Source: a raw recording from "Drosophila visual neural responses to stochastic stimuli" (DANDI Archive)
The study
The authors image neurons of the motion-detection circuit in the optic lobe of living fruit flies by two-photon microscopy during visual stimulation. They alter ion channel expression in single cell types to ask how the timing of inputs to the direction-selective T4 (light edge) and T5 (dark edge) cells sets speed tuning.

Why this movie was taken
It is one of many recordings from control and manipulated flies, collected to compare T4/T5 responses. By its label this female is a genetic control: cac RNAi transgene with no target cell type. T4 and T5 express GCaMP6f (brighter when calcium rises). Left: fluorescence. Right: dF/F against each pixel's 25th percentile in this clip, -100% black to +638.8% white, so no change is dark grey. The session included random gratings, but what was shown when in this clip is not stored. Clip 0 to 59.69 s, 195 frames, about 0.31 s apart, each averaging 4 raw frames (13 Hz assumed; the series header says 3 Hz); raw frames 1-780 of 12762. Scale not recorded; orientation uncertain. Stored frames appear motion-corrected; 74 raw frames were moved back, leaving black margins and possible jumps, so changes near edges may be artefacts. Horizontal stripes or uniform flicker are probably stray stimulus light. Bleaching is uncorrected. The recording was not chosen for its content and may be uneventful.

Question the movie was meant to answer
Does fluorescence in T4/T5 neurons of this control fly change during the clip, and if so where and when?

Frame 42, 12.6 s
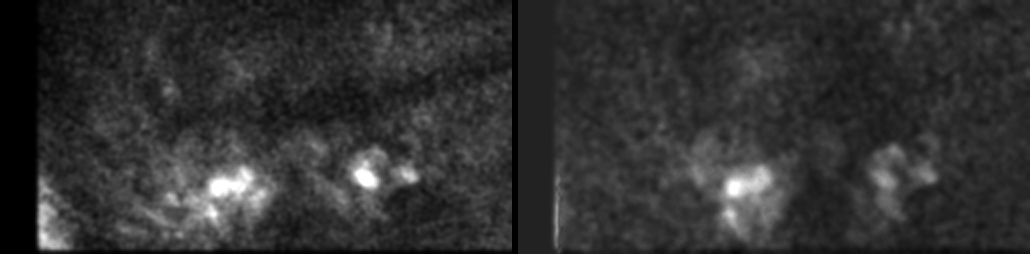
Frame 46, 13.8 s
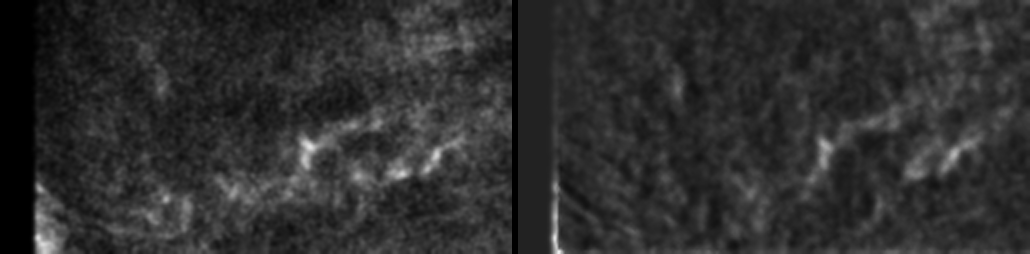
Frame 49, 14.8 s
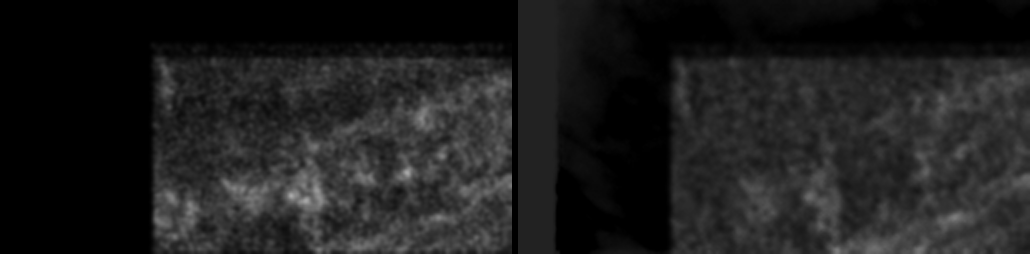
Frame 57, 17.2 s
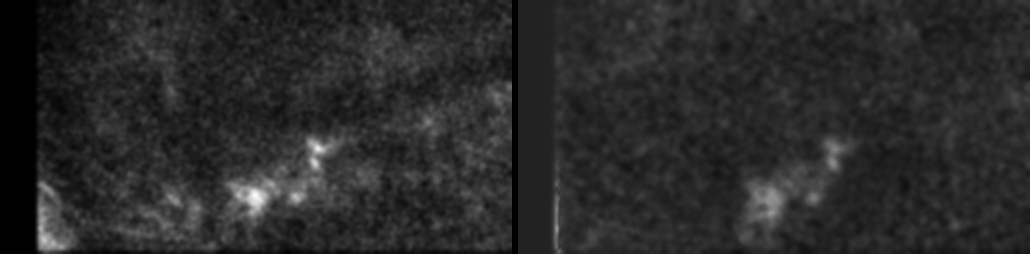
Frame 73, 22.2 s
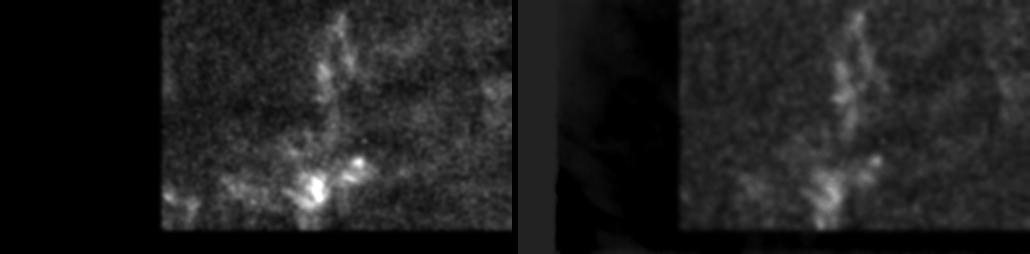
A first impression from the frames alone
Activity crosses the same neuropil in opposite orders, twice each way, at a similar apparent speed. Seen: activity runs inward at about 11.7-12.9 and 23.7-24.9 s and outward at 33.2-35.4 and 45.8-47.4 s, while the looped fibres stay in place. The notes put the distances at nearly a quarter of the field in under 1 s, over a third in about 1.2 s, and over half in just over 2 s, so all are near 0.25-0.3 field widths per second. The inward cloud at 11.7 s and the outward patches at 34.8 and 47.1 s lie in broadly the same neuropil beyond the fibres. Known: a single T4 or T5 subtype prefers one direction and its terminals are retinotopic. Inference: an edge moves both ways at one speed. If the very same processes carry both orders, then either two subtypes or layers are unresolved here, or these processes are weakly direction-selective.

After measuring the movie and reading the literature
Opposite sweeps favour neighbouring layers in fly brain
In a fly's motion-vision neurons activity sweeps along a curved band one way twice and then the other way twice, mainly in two neighbouring strips; the sweeps recur at about the same times in all six flies examined and the two strips are clear in the four control flies, as expected if an edge crossed the screen in both directions.

Limits first. The stimulus log is not stored, the layers carry no marker and single terminals were not resolved, so the cause, layer names and single-process selectivity are inferred. The two-band pattern was not clearly shown in 2 of 2 Mi1-slowpoke flies, whose frames jitter more.

The first reader saw activity cross one neuropil in opposite orders, twice each way, at a similar apparent speed. All four sweeps are real: position tracks peak time at r = 0.99 and 0.98 inward, -0.99 and -0.98 outward, frame shuffling destroys this, and 0 of 3 quiet windows show it. Three of four speeds are 0.27-0.28 field widths per second; the second inward run is nearer 0.40.

The 'same processes' part does not hold as the main account. Inward activity peaks in a lower, outer band and outward activity in the adjacent inner band, some 6-24 half-size pixels away. In the second run of each kind, which did not guide the dividing line, the expected band was stronger in 17 of 18 column bins. Separation is incomplete. The weaker band usually reaches 0.1-0.9 of the stronger and sometimes exceeds it; the first inward run is broad in the left limb; and in the first outward run the weaker band often peaks one to three frames earlier, which blur cannot explain. Some weakly selective processes therefore remain possible.

The sweeps and their reversal recur at similar clip times in 6 of 6 flies, so a shared stimulus is far likelier than spontaneous waves. Two bands with opposite preference appear in 4 of 4 controls: preferences learned from one run pair hold in the other for 131 of 149 blocks, and in reverse for 120 of 136.

Processing could not have made the sweeps: interior jitter is about 2 pixels while activity travels over 100, and the missing margins fall outside the key frames. Averaging four raw frames limits speed precision, and smoothing and out-of-focus light may inflate the overlap between bands. The fixed 25th-percentile baseline does not create order, and each run was measured against frames just before it.

The best explanation is a retinotopic response to an edge moving one way twice and then back twice, carried mainly by opposite-preferring T4/T5 subtypes in neighbouring layers, probably of the lobula plate. This is known organisation: direction-specific sublayers were imaged with gratings (PMC5047565), and another study opens recordings with four-direction light and dark edges to assign layers (PMC13211874). The source paper could not be opened. What is left is a way to recover stimulus epochs from this clip, not new biology.

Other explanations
(1) The same weakly direction-selective processes carry both orders: about 5% as the main account. For: weaker band responds, Jaccard overlap, median |index| 0.23 in the left limb, inward 1 broad in the left limb. Against: opposite band offsets in 17 of 18 held-out column bins and preferences kept in 4 of 4 controls. Blur, the max-over-window measure and noise may explain some of the overlap, but not the earlier weak-band response in outward 1, which may be another process or another part of the stimulus. (2) Left limb is dendrites with mixed subtypes, terminals only elsewhere: about 12%. For: weaker left segregation. Against: peak offsets have opposite signs there too in 4 of 4 runs. (3) Tissue motion, focus change or registration: below 2% for the sweeps; activity travels over 100 px, jitter is about 2 px. (4) Spontaneous wave: below 2%; similar times in 6 of 6 flies. (5) Stray stimulus light: below 2%; the signal follows the curved tissue, not scan lines.

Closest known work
Nearest: PMC5047565 (opened, passages), two-photon imaging of GCaMP5 in T4/T5 terminals; four grating directions each activate specific lobula plate sublayers. Same: direction by layer. Differs: gratings; no paired opposite sweeps in the passages read. PMC13211874 (opened, passages): T4/T5 recordings start with ON and OFF edges at 20 deg/s in four directions to select terminals, and pixels are assigned to layers A-D. Same: similar probe and map. Differs: other study, C2/C3 manipulated. PMC10522332 (opened, passages): regions classed T4- or T5-dominant by light versus dark edges. PMC6361130 and PMC5997761 (not opened, abstracts): four subtypes, four directions, four layers. Left as new: only that this stored clip contains these sweeps and that they can recover stimulus epochs; no new biology.

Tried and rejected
Whole-frame registration locked onto the moving left frame edge, so stored coordinates were used after checking jitter. Jaccard overlap was uninformative because the threshold covers more than a layer. Timing in the middle and right regions of the main movie was mixed, with later sustained responses there. The translation null is weak because sliding along a layer preserves the pattern; its maxima exceed the observed r in all four controls (0.55, 0.90, 0.74, 0.65 against 0.51, 0.81, 0.72, 0.61), so held-out blocks and band ratios were used. Blur as the sole cause of weak-band responses was rejected for outward 1 by its lags. Bands in the Mi1-slowpoke flies were not interpreted because of motion.

